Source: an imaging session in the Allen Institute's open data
# Busy between images, last in the run: how inhibitory cells take turns in mouse visual cortex

Near the surface of this mouse's visual cortex, a group of inhibitory neurons grew active in the grey gap between images and fell back once each image arrived. They therefore peaked about a fifth of a second before most of their neighbours. When the mouse broke into a run, they trailed instead. The cells that respond throughout each image were halfway to their running level within about half a second, while the shallow gap cells took nearly a second and a half. About half of that lag remained in estimates of spiking.

The type of these gap cells is unknown, but they behave much like VIP interneurons, the cells usually placed at the start of the chain by which running changes cortex. Here they gained the most from running, but they got there last. The comparison is possible because inhibitory cells of all kinds were recorded together, in an animal still learning its task.

## The circuit and the animal

Inhibitory neurons divide their work. Parvalbumin (PV) cells pool local excitation and inhibit the bodies of pyramidal cells. Somatostatin (SST) cells inhibit dendrites. VIP cells and SST cells inhibit each other, so VIP activity can release pyramidal cells from inhibition. Further types occupy layer 1, where long-range inputs arrive. In molecularly identified cells, visual responses differ mainly between the broad classes, whereas sensitivity to arousal varies even among fine subtypes (Bugeon et al., 2022, Nature).

This male mouse expressed the calcium indicator jGCaMP8s in inhibitory neurons generally. The results describe 411 cells in a 400 µm wide patch of primary visual cortex, at eight depths from 26 to 318 µm, each sampled about 11 times a second for an hour. Their molecular types are unknown, so every type assignment below is a guess. Activity is given as percent change in fluorescence (ΔF/F), and differences as points on that scale.

One of eight natural images flashed for 250 ms, followed by 500 ms of grey, and repeated until it changed to another. A lick just after a change (a hit) earned water. A premature lick postponed the change.

The mouse was at the training stage that introduces natural images, and it was impatient. It cut short 83% of trials by licking early, so one image could repeat as many as 261 times. For 38 minutes it mostly sat, catching 54 of 60 changes but also licking at 35% of the repeats that followed a pause in licking. After that it ran 59% of the time and caught only 12 of 92 changes.

## Movement sets the level of inhibitory activity

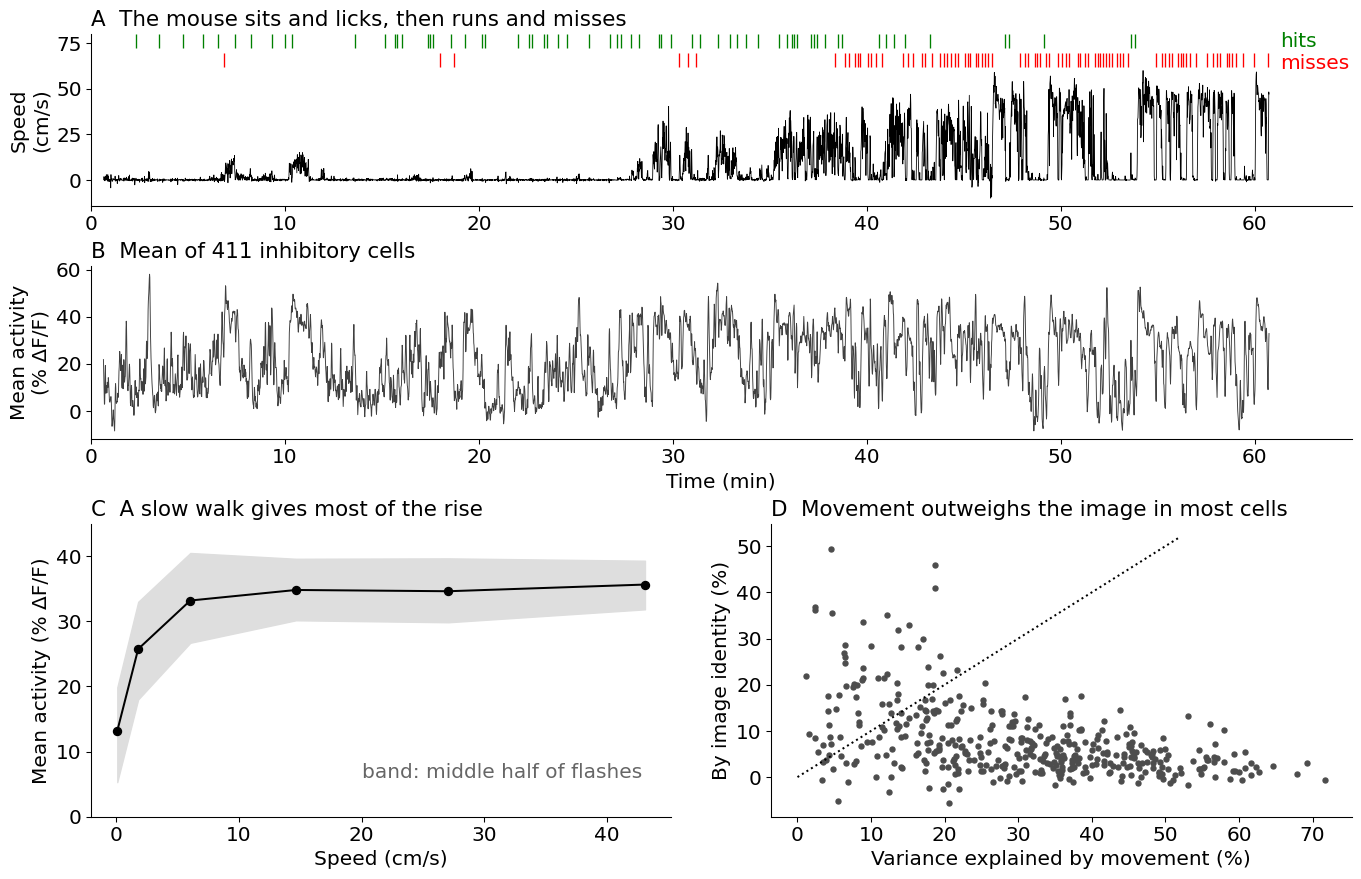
The population averaged 13% ΔF/F when the mouse sat and 35% when it ran. That step is five times the 4.4-point ripple produced by a repeated flash. Running raised 352 of the 411 cells beyond chance and lowered only nine. Those nine all lay at 200 µm or deeper, and their flash responses were about three times the typical size.

Movements of the running disc predicted 69% of the flash-to-flash variance in mean activity on held-out data. In the median cell, movement alone accounted for 30% of the variance and image identity for 5%. Movement was the larger influence in 86% of cells.

Little movement was needed. A walk of 3 to 10 cm/s already gave 33% ΔF/F, against 36% above 35 cm/s. This plateau is partly exaggerated by fast running coming late in the hour: within the last 14 minutes, walking gave only 55% of the full rise. Even while the mouse sat, the same pattern of cells waxed and waned, following small twitches of the disc (correlation 0.51).

The likely cause is an arousal signal that accompanies any movement, acting on inhibitory cells directly and through their excitatory neighbours. Without a pupil measurement, arousal and movement cannot be separated here. The breadth of the effect agrees with the report that running raises VIP, SST and PV activity alike during visual stimulation (Pakan et al., 2016, eLife).

## Each flash passes activity from one set of cells to another

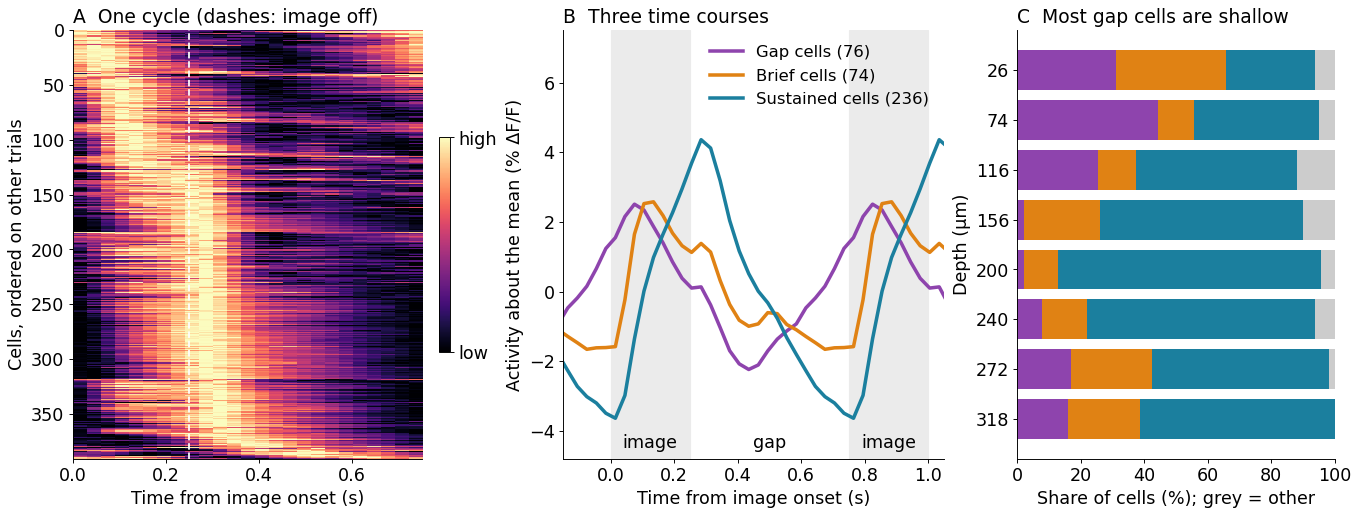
On top of that level, 391 cells (95%) followed the flash rhythm. Their peaks clustered at two times, about 0.1 and 0.29 s after image onset, and 92% kept their timing class across separate halves of the trials. Three descriptive groups cover most of the cells, although they grade into one another.

Gap cells (76 cells, 18%) climbed during the second half of the grey interval. They peaked about 75 ms after image onset, then fell through the rest of the image and reached a trough at about 0.44 s. Brief cells (74 cells, 18%) did not climb beforehand. They jumped at image onset, peaked at about 135 ms and sagged while the image was still on. Sustained cells (236 cells, 57%) rose throughout the image and peaked at about 285 ms, just after it ended. Their swing was the largest, 8 points against 4 to 5 in the other groups.

The gap cells' early peak is not a fast answer to the image. In the shallow ones, estimated spiking was highest in the last 150 ms of grey and fell by more than half during the image. The peak marks where their climb is cut short.

Gap cells made up 34% of the cells from 26 to 116 µm, roughly layer 1 and the top of layer 2. They almost vanished at 156 to 200 µm (2 of 97 cells) and returned to 13% below that. The glow of the surrounding tissue fell late in the gap, so subtracting it could exaggerate their climb. Before that correction, 65 of the 76 still climbed, 39 of them significantly. Most of those were shallow; the deep gap cells as a group climbed only after correction and are less certain.

In well-trained mice doing this task, VIP cells ramp up between familiar images and are suppressed by them, whereas novel images excite them (Garrett et al., 2020, eLife). Some shallow gap cells may therefore be VIP cells. Other layer 1 types are at least as likely, since about two-thirds lay in the top two planes, and gap cells were scarce at 156 to 200 µm, where VIP cells are normally common. Either way, the ramp is present before the animal has learned to withhold its licks, although it may have seen these images on earlier days. The sustained cells probably include both PV and SST cells, driven by the local pyramidal population.

## Gap cells trail when running begins

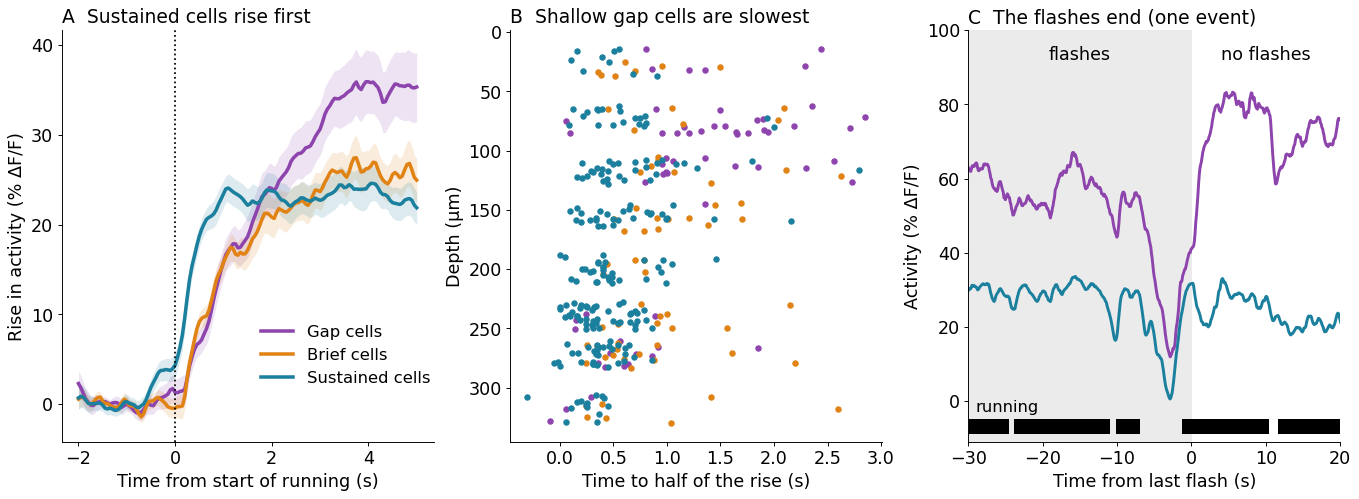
The mouse made 25 clean starts from rest, all after minute 28. Among cells that rose at these starts, sustained cells reached half of their rise after a median 0.40 s, brief cells after 0.82 s and gap cells after 1.10 s. The disc itself reached half speed at 0.6 s, so the sustained cells ran ahead of the animal's acceleration. By three to four seconds the gap cells had overtaken them, with a gain of 34 points against 24.

The order was dependable. Sustained cells led gap cells on 23 of the 25 starts, and each cell's delay was similar across separate halves of the starts (rank correlation 0.81). Depth alone did not explain it. Within the top three planes, gap cells took 1.45 s and the sustained cells beside them took 0.52 s. The deeper gap cells were quick, at 0.5 s, and may be a different kind of cell.

Starts fell at all phases of the flash cycle, and the lead remained when activity was read only at the ends of the grey gaps. The surrounding tissue rose equally fast around all groups. Slow calcium handling may contribute, since gap cells also fell about 0.2 s later when the mouse stopped. Estimates of spiking, which partly discount that slowness, shrank the lag from 0.7 to 0.4 s but did not remove it. During brief seated twitches the lag was only about 0.1 s, so it belongs mainly to the entry into continued running.

In the well-known disinhibition model, running excites VIP cells, which silence SST cells and so release pyramidal cells. Nothing here looks like a broad silencing, and the most VIP-like cells are the slowest to reach their running level. One possible explanation is that two drives arrive. Fast excitation tied to movement would recruit the sustained cells, and slower neuromodulation would build up in the shallow cells over seconds. Alternatively, the first surge of inhibition may itself hold the gap cells back. A small early response in gap cells could still matter, so these timings do not establish what causes what.

## Repeated images appear to hold the gap cells down

Running increased the gap cells' rhythm as well as their level. Their swing over the flash cycle grew from 2.9 to 6.4 points, while that of sustained cells grew from 5.8 to 8.9. The same held within shorter stretches of the session, so slow drift is not the cause.

A climb before each image could be a timed expectation, or simply recovery from the last image. No flashes were omitted at this training stage, but the end of the session gave one natural test (panel C above). The flashes stopped just after the mouse, following a five-second pause, had set off on a new run at about 41 cm/s. The gap cells rose to 75% ΔF/F and stayed high for the remaining 20 seconds, against 54% in stretches of equally fast running with flashes. The excess lay almost entirely in the shallow gap cells. Sustained cells showed none, at 24% against 30%.

The fresh start explains much of that rise, but probably not all. From 3 to 11 s after 14 other fast starts, gap cells averaged 54% and reached at most 70%, against 79% after this one. Early in the hour, though, a bout of walking drove them as high with the flashes on.

Activity that stays high long after the next image was due favours release from suppression over a precisely timed prediction. On this reading, arousal pushes the gap cells up and each repeated image knocks them down, so a stronger push yields a larger swing. VIP cells are known to be suppressed by high-contrast patterns (Millman et al., 2020, eLife). This was a single event, however, and the end of the task may itself have aroused the mouse.

## Faster responses to an image tend to be cut off harder

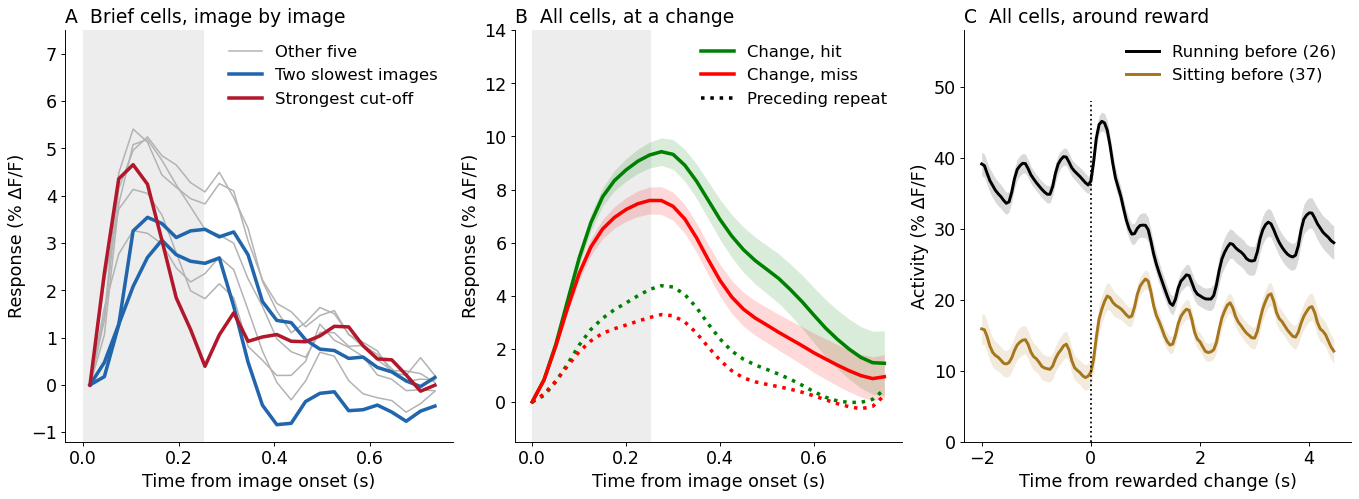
The eight images produced different time courses in the same cells. Brief cells reached half of their response after about 45 ms for the three fastest images and after about 85 ms for the two slowest. With the slow images they held their response, losing only 7% and 16% of it by the time the image ended. With one of the fast images they lost 92% while it was still on the screen, and 72 of the 74 cells took part in that fall. That image was exceptional. It alone gave a deep cut-off before correction for the surrounding glow, which itself fell by nearly 40%, and it stalled the sustained cells too.

Across the eight images, earlier onset went with a deeper cut-off (rank correlation 0.81), whereas the size of the response did not predict it. A deeper cut-off also went with a larger swing in the gap cells (0.76), though clearly only after that correction. The extremes were the same before and after the mouse lost interest in the task. Eight images are few, but the pattern suggests that a fast input recruits a delayed brake, through inhibition or through withdrawal of excitation. The sustained cells as a whole are unlikely to be that brake, because the image with the deepest cut-off gave them their smallest swing.

Although image identity explained little in the typical cell, the rise evoked across the population by a single flash identified the image 69% of the time in held-out parts of the session, where chance is about 14%. The standing level of activity did better, at 97%, because it carries a trace of earlier repeats. It gave 93% even in the grey gap before a flash, but only 43% on the first flash of a new image. Read this way, sixty sustained cells gave 82% and sixty gap cells 61%, and a readout fitted while the mouse sat was still 97% correct while it ran. Movement thus shifts the population in a way that leaves the image pattern readable. That pattern is probably inherited from the particular excitatory cells that each interneuron samples.

## A change is registered even when the mouse ignores it

A new image more than doubled the population response, from 3.2 to 7.4 points, measured 0.1 to 0.35 s after onset (panel B above). The increase was significant in 226 cells, and only three showed a decrease. Even the gap cells joined in: a repeat lowered them by 1.2 points in this window, but a change raised them by 1.8.

The advantage lasted for one flash. After allowing for movement and image identity, the response was 6.8 points on the first presentation, about 3 on the second and 3.9 on the third to tenth. The mouse's impatience supplied 35 runs of more than 40 repeats, and beyond the fortieth the response was still 3.4 points. Adaptation is therefore mostly complete after a single exposure, and the circuit goes on answering an image it has seen for half a minute or more. Rapid depression of image-specific excitatory inputs would be enough to produce this.

Responses were somewhat larger on hits than on misses, 8.3 against 6.8 points, but so were responses to the preceding repeat. The extra response due to the change was 4.7 points on hits and 4.0 on misses, a difference within chance, though a modest one could be missed. The rise evoked by the change flash identified the new image on 88% of hits and 85% of misses. Because most misses came late, this is largely a comparison of an engaged mouse with a disengaged one. The inhibitory cells kept reporting changes after the animal stopped acting on them, which suggests that the lapse lay beyond this stage of vision.

## What follows a reward depends on whether the mouse stops

On 26 hits the mouse was running and slowed almost to a stop to drink (panel C above). Between 1.5 and 3 s after the change, the population lay 14 points below its earlier level, and 307 cells were significantly lowered. Taken alone, this would look like suppression by reward. Yet 22 stops without reward produced a similar drop of 16 points.

On 37 hits the mouse was already sitting, and activity rose by 4 points, mostly in the sustained cells. In all, 117 cells rose and five fell. The large dip after reward is thus best explained by the loss of running drive. The small rise could come from reward, licking, the new image or fidgeting, since small movements of the disc more than doubled.

## What remains open

Two striking signals cannot be trusted as biology. A sharp pulse just before licks was largest at the edge of the imaged field, went up in some cells and down in others, and lacked the slow decay of a calcium signal. It was almost certainly brain movement. The edge cells are left out of the results above, but smaller pulses in the rest may touch the responses on hits. Also, at matched running speed, activity in the shallowest plane fell from 43% to 23% ΔF/F late in the hour and that in the next three planes by about 30% of its level, while cells at 200 µm and below barely changed. The upper layers may track engagement, but those planes also drifted most in focus, by 6 to 12 µm.

What this one session does support is that inhibitory cells take turns, in a way that depends on the event. Shallow gap cells fill the pauses between repeated images and trail at the start of a run. Whether they are VIP cells, and whether their ramp sharpens as the mouse learns to wait, requires molecular identification and later sessions from the same cells.

